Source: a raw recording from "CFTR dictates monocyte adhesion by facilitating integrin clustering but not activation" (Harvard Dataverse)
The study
The authors ask how CFTR, the channel mutated in cystic fibrosis, affects monocyte adhesion and the integrins involved. In this assay, monocytes are perfused through a chamber that the paper describes as coated with P-selectin and ICAM-1, with or without the chemokine CCL2 and with 0, 10 or 50 µM CFTR inhibitor.

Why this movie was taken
It is one of many fields recorded on three experiment days to compare these conditions. Here CCL2 is present and the inhibitor is at 10 µM (compound and timing not recorded); no addition during the movie is recorded. 'Adherence' names the assay, not each cell's behaviour. Greyscale transmitted light with DIC-like relief; nothing is labelled, so integrins cannot be seen. One panel, 512 x 512 px, about 0.97 µm per pixel (inferred); 30 raw frames, 0.1 s apart (inferred), 0 to 2.9 s, without registration or shading correction. Flow is right to left (inferred). Dark bands at the top or bottom appear to be channel walls. Monocyte source, shear stress and time since perfusion began are unknown; cell density varies between fields.

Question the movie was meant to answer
With CCL2 and 10 µM CFTR inhibitor, how many monocytes in the field are stationary and how many move under flow?

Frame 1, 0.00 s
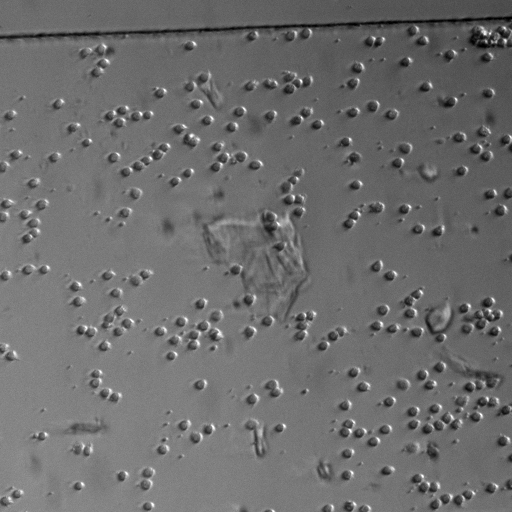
Monocytes are being carried by flow over a surface that stands in for inflamed endothelium, described as coated with P-selectin and ICAM-1. In other work, PSGL-1 on the monocyte forms short-lived bonds with P-selectin that slow the cell into rolling. CCL2 then signals through CCR2 and Gi to activate β2 integrins such as LFA-1 and to gather them into clusters; chemokines can switch LFA-1 within about a second [PMC3392659], and its binding to ICAM-1 arrests the cell. In other work, CFTR-deficient monocytes cluster β2 integrins poorly although activation is normal, and adhere less [PMC13685610]. The experiment probes that last step by giving CCL2 with 10 µM CFTR inhibitor; if CFTR matters here, fewer cells should hold firm.

Roughly 200 monocytes, about 11 µm across, already populate the field beside the channel wall. Most are sharply focused in much the same plane, so they probably lie on or near the coated surface. Nearly all remain round, without the flattened outline of a spread cell, so any arrest is probably early or not followed by spreading. Many sit in pairs, short strings and clumps, perhaps because captured cells snag later ones, though aggregates could also have arrived intact. A single frame cannot separate arrested cells from slow rollers or settled cells; displacement over the next 2.9 s will sort moving from stationary, but not show which bonds hold them.

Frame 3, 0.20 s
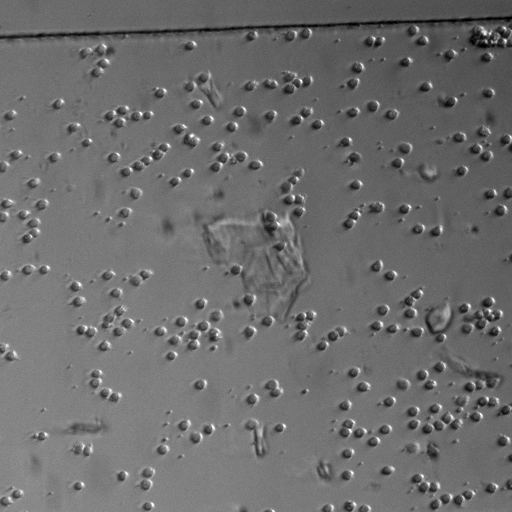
Most monocytes are holding against a slow but real flow. Tiny suspended particles pass downstream at about 40 µm/s, with one slower at about 11 µm/s, while neighbours, strings and clumps keep their positions over 0.2 s, including single cells with no visible neighbour to block them. That fits firm arrest, presumably through CCL2-activated integrins binding ICAM-1 despite 10 µM inhibitor. However, 0.2 s cannot exclude very slow rolling, selectin tethering between steps, or non-specific sticking.

Two monocytes creep downstream, one near the downstream edge of the field, the other the upstream cell of a pair that lies upstream of the large sheet of debris. Each advances about 2 µm, near 9 µm/s, while its neighbours stay put, so the stage has not drifted. The leading cell of a short string and a cell beside the channel wall also begin to slip, by less than 1 µm. In a clump on the far side of the sheet from the wall, one of two overlapping cells swings about 1 µm across its partner. All move more slowly than most of the tracked particles, which suggests braking by the surface, probably through P-selectin bonds that form at the front as they break at the rear. The particles and cells share one direction, which confirms right-to-left flow.

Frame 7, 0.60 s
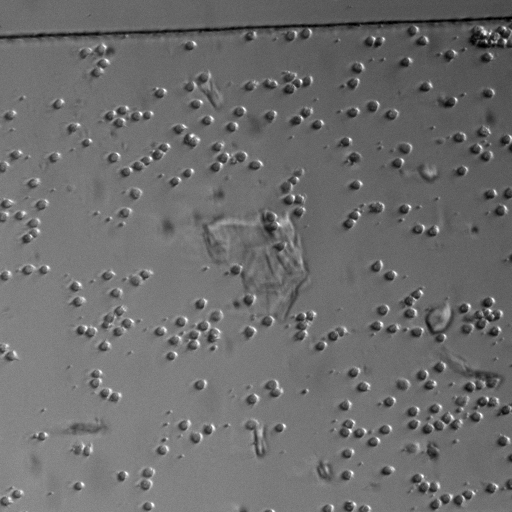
Nearly the whole monocyte population keeps its grip as the flow quickens slightly: suspended particles now pass at about 46 µm/s, yet strings, clumps and isolated cells hold position over another 0.4 s, so any rolling among them must be slower than about 1 µm/s. Their persistence strengthens the case for arrest, but does not show whether activated integrins or non-specific sticking holds them.

The two creeping cells are still moving downstream, each advancing 3-4 µm (8-9 µm/s), and neither has visibly arrested or torn loose. The leading cell of the short string edges about 1.7 µm away from its companions, and the one beside the channel wall slips about 1.2 µm. In the clump beyond the debris sheet, the overlapping cell swings nearly 2 µm further around its stationary partner. Movement this slow fits rolling on P-selectin, where bond rupture at the rear sets the pace; in neutrophils, transient β2 integrin binding to ICAM-1 slows rolling further [PMC9564206]. Poor integrin clustering, which other work finds when CFTR is missing [PMC13685610], could leave such cells short of arrest, but one field cannot show this. With shear unknown, weak flow nudging loosely settled cells also remains possible.

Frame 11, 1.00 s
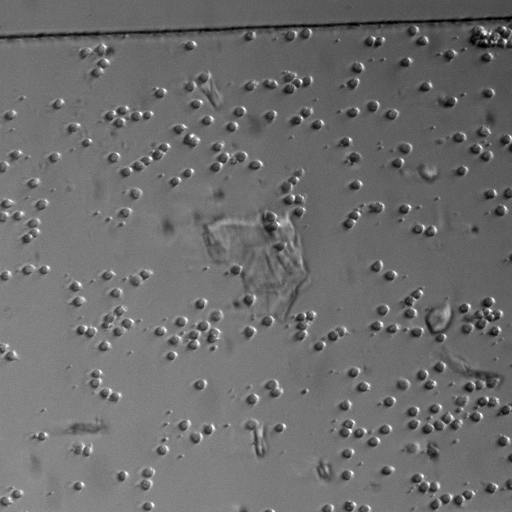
The flow slackens, and the slow monocytes slacken with it. Suspended particles drop from about 46 to 32 µm/s; the two fastest creeping monocytes fall from 8-9 to about 5 µm/s, and the string's leading cell from about 4 to 3 µm/s. Because freely carried particles slow by much the same fraction, the change reflects the fluid rather than new integrin bonds, assuming even frame spacing.

The upstream cell of the pair has almost closed on its stationary partner, so if it stops next, physical blocking would be as plausible as integrin arrest. The leading cell of the string gains another 1.2 µm on its companions and the cell beside the wall about 0.7 µm. In the clump beyond the debris sheet, the swinging cell moves only about 0.7 µm and is coming to rest against its partner. That is the nearest thing to a new arrest so far, but partner contact explains it as well as LFA-1 does.

Strings, clumps and most isolated cells keep their spacing, and none visibly tears loose. Stable adhesion therefore remains the main behaviour in this field despite 10 µM inhibitor, though integrin bonds and non-specific sticking still look alike. Continued slow travel fits P-selectin bonds breaking and reforming, but flow pushing a loosely settled cell could do the same.

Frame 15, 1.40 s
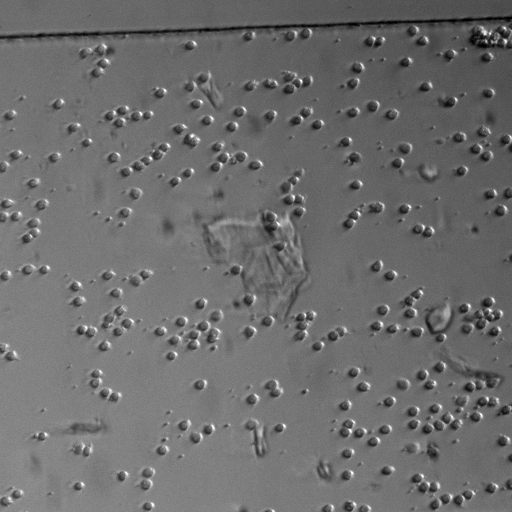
The upstream monocyte of the pair has rolled up to its stationary partner: it advanced about 3 µm, the gap has closed and the two outlines now touch. The partner has not shifted, so its attachment, possibly LFA-1 on ICAM-1, withstands this slow contact. If the rolling cell stops here, a physical block or cell-cell bonds could hold it without any integrin activation. In other work, L-selectin on one cell can bind PSGL-1 on another [PMC3581448], which is one way strings like those in this field might grow. In the clump beyond the debris sheet, the cell that had been swinging around its partner has now come to rest against it, so contact can end movement here.

The flow picks up again, with suspended particles near 41 µm/s. The pair's cell recovers to about 7 µm/s and the string's leading cell to about 4 µm/s, while the creeping cell near the downstream edge holds about 5 µm/s as it nears a stationary neighbour. The earlier slowing was therefore not a step toward arrest. The cell beside the wall shifts only about 0.5 µm. The other monocytes keep their places, so stable adhesion still dominates.

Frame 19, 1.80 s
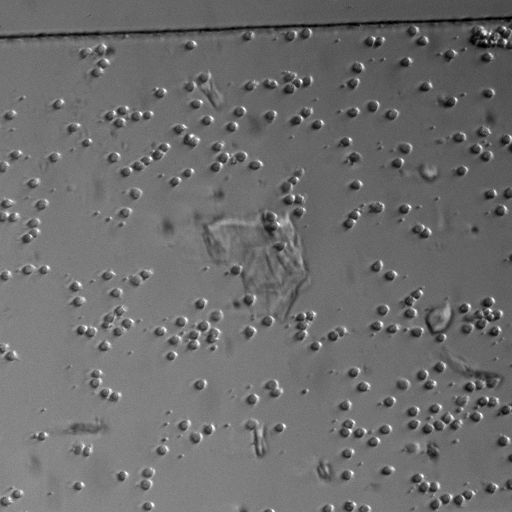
Contact with its partner has not stopped the upstream monocyte of the pair. It advances another 3 µm, about 7 µm/s, and shifts almost 1 µm sideways, so the two outlines overlap more and it appears to be swinging around the stationary cell. This weakens the idea at 1.40 s that the partner would simply block it, and suggests that no high-affinity LFA-1 bond has yet pinned it. Flow, now near 52 µm/s at the suspended particles, may be pivoting it about the contact, on surface P-selectin bonds, cell-cell bonds or both. The partner does not budge, so its own attachment carries the added push.

The creeping cell near the downstream edge moves about 2.5 µm and now meets its stationary neighbour; it too slips about 1 µm sideways, so this second contact begins as a glide around the neighbour. The string's leading cell gains about 2.3 µm on its companions, quickening with the flow, and the cell beside the wall advances almost 1 µm. The wall cell's steps have all pointed downstream and now add up to about 4 µm, so it is a slow mover. None of these four has arrested. The remaining monocytes largely hold their places, so stable adhesion persists despite the inhibitor.

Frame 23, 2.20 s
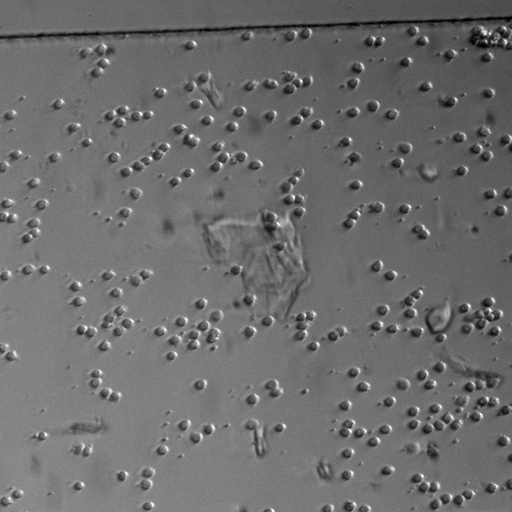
The paired monocyte keeps turning around its stationary partner instead of stopping against it. Over 0.4 s it advances about 1.6 µm and slips about 1 µm sideways, so the pair's axis rotates while the partner holds. Its advance slows although the suspended particles still pass near 52 µm/s, so here the contact itself, not the fluid, is the likely brake. This supports the pivot proposed at 1.80 s, with no sign yet of integrin arrest.

The cell near the downstream edge behaves alike: it gains about 1.7 µm and slips about 1 µm sideways around its neighbour, which stays put. It is slower than in the previous interval but is sliding, not stopped. Contact may be braking it, so even a full stop there would not show that LFA-1 had engaged. The string's leading cell has no such obstacle downstream and travels another 2 µm, keeping its pace while the flow stays fast. The cell beside the wall advances about 1.2 µm, close to its fastest pace so far.

The other monocytes stay attached, still mostly round, but one formerly steady isolated cell between the pair and the wall shifts about 0.2 µm downstream, too little yet to call a release.

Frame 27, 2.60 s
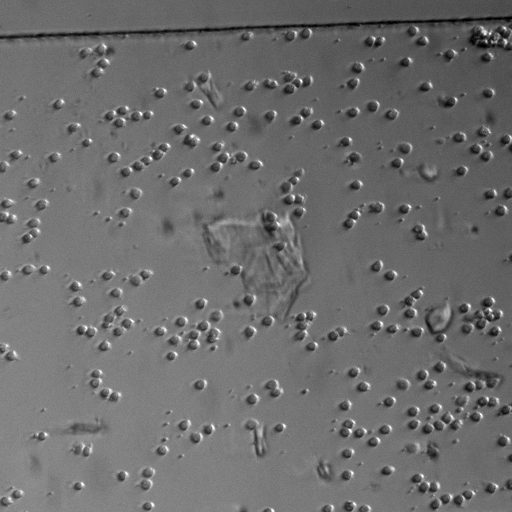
The paired monocyte has swung most of the way around its stationary partner, so the pair's axis now lies almost across the flow. It advances about 2 µm and slips about 1 µm sideways, roughly 6 µm/s along its path, while the partner stays put. It speeds up although the suspended particles have slowed to about 33 µm/s, probably because it is clearing the obstacle. This strengthens the pivot reading: the contact guides the cell without locking it, and the cell still shows no sign of arrest. Flow probably supplies the torque, with P-selectin or cell-cell bonds giving way around the contact.

The cell near the downstream edge gains only about 0.6 µm and slips a similar distance sideways, so its slide around the neighbour is coming to rest. The flow slackened at the same time and the slowing began at contact, so fluid and obstruction explain it as well as LFA-1 engagement does. The string's leading cell, with nothing in its path, gains about 1.6 µm, slowing as the flow does; the cell beside the wall advances about 0.5 µm.

The rest of the population keeps its grip, apart from the isolated cell between the pair and the wall, which edges another 0.2 µm downstream. Stationary cells still greatly outnumber movers despite the inhibitor.

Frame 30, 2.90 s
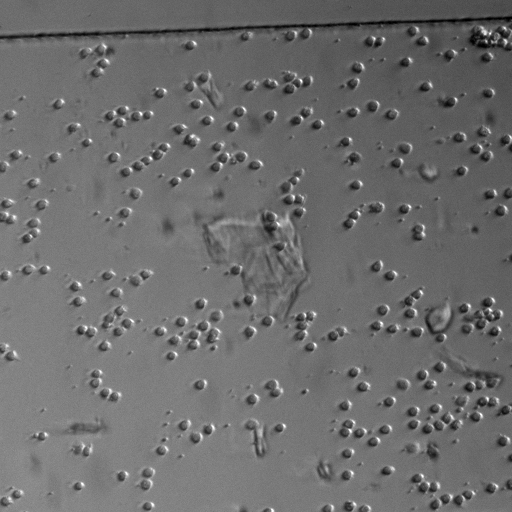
The paired monocyte completes its swing onto its stationary partner's flank: another 2-3 µm downstream in 0.3 s, about 8 µm/s, puts the pair's axis squarely across the flow. It neither locks nor breaks free, so it probably keeps swapping weak bonds, with the surface, its partner or both. The string's leading cell gains about 1 µm, slowing in step with the suspended particles, so the fluid explains it. The cell near the downstream edge is now almost still against its neighbour, so obstruction still explains its stop as well as LFA-1 does. The cell beside the wall advances another 0.6 µm. The isolated cell between the pair and the wall, steady until about 1.8 s, has now slipped nearly 1 µm, perhaps a first loosening.

Over 2.9 s, then, roughly 200 monocytes hold their places, while four clearly creep and a fifth swung about 4 µm around a partner before resting. With CCL2 and 10 µM inhibitor, most cells present therefore resist this slow flow, and I saw no clear transition from rolling to integrin arrest. In a same-day field without CCL2 or inhibitor, about four in ten monocytes creep, so holding this complete is unlikely to be non-specific sticking alone. Whether CFTR inhibition weakened adhesion needs CCL2 fields without inhibitor: cells that never stuck would already have washed away.

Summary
Monocytes resist flow through bonds with a surface described as coated with P-selectin and ICAM-1. In other work, PSGL-1 on P-selectin supports rolling, and CCL2 signalling activates and clusters the β2 integrins that hold ICAM-1; CFTR-deficient monocytes lose the clustering [PMC13685610]. From 0 to 2.9 s, nearly all of roughly 200 round monocytes keep their places while tiny suspended particles pass downstream at up to about 43 µm/s on average.

One cell creeps about 19 µm downstream (6-7 µm/s), touches a stationary partner by 1.40 s and swings onto its flank by 2.90 s. A second, near the downstream edge, covers about 13 µm by 2.20 s, slides partly around a neighbour and nearly stops. The leading cell of a string moves about 13 µm away from its companions (4-5 µm/s), and a cell beside the channel wall moves about 6 µm (2 µm/s). A fifth, in a clump, swings about 4 µm around a partner and rests by about 1.2 s. Rolling on selectin bonds is a likely cause, but weak flow pushing loosely settled cells is possible. No cell visibly tears loose or arrests without an obstacle.

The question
About 200 monocytes are stationary and five clearly move, roughly 2%; clumps make the total approximate. Comparing 0.00, 1.40 and 2.90 s shows this best, because the movers shift while their neighbours hold. Two movers end nearly still against partners, leaving three clearly in motion. A few others slip 1-2 µm, including one at the upstream edge of the field and an isolated cell that starts after about 1.8 s.

The movie answers the count clearly for creeping cells, with a floor: movement below about 0.5 µm/s would pass as stationary, and fast free cells could be missed between frames. It only partly addresses adhesion, since shear is unknown and integrins are unseen. Same-day fields help: 4 of 309 and 8 of 103 cells move in two others with CCL2 and 10 µM inhibitor, but 38 of 87 without either and 36 of 95 with 50 µM inhibitor alone. That fits CCL2-dependent arrest surviving 10 µM inhibitor, though these are single fields at different densities and flow may differ. CFTR's effect still needs CCL2 fields without inhibitor.

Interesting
First, free cells follow the fluid, whereas touching cells follow their contact. Particles and the string's leading cell quicken and slacken together, slow near 0.8 s and fast near 1.8 s, so these speed changes need no bond changes. The monocyte pivoting around its partner slows near 2.0 s while the flow is fast and speeds up as it clears the flank. The motions are clear if frames are evenly spaced; the cause of the pivot is a guess. Blocking L-selectin or PSGL-1 and tracking many collisions would test it.

Second, a few monocytes creep beside neighbours that hold. They may have less clustered or less active LFA-1, belong to another subset, or have landed recently. The difference is clear, the reason unknown; the wall cell's slowness may simply reflect slower flow there. Tracking cells from landing, with LFA-1 activation and clustering reporters and subset markers, would separate these.

Third, many monocytes sit in strings and clumps from 0.00 s. Captured cells may snag later arrivals, but clumps could arrive intact or form by chance. I am moderately sure of clustering and unsure of its origin. Filming from the start of perfusion and comparing spacing with random placement would help.

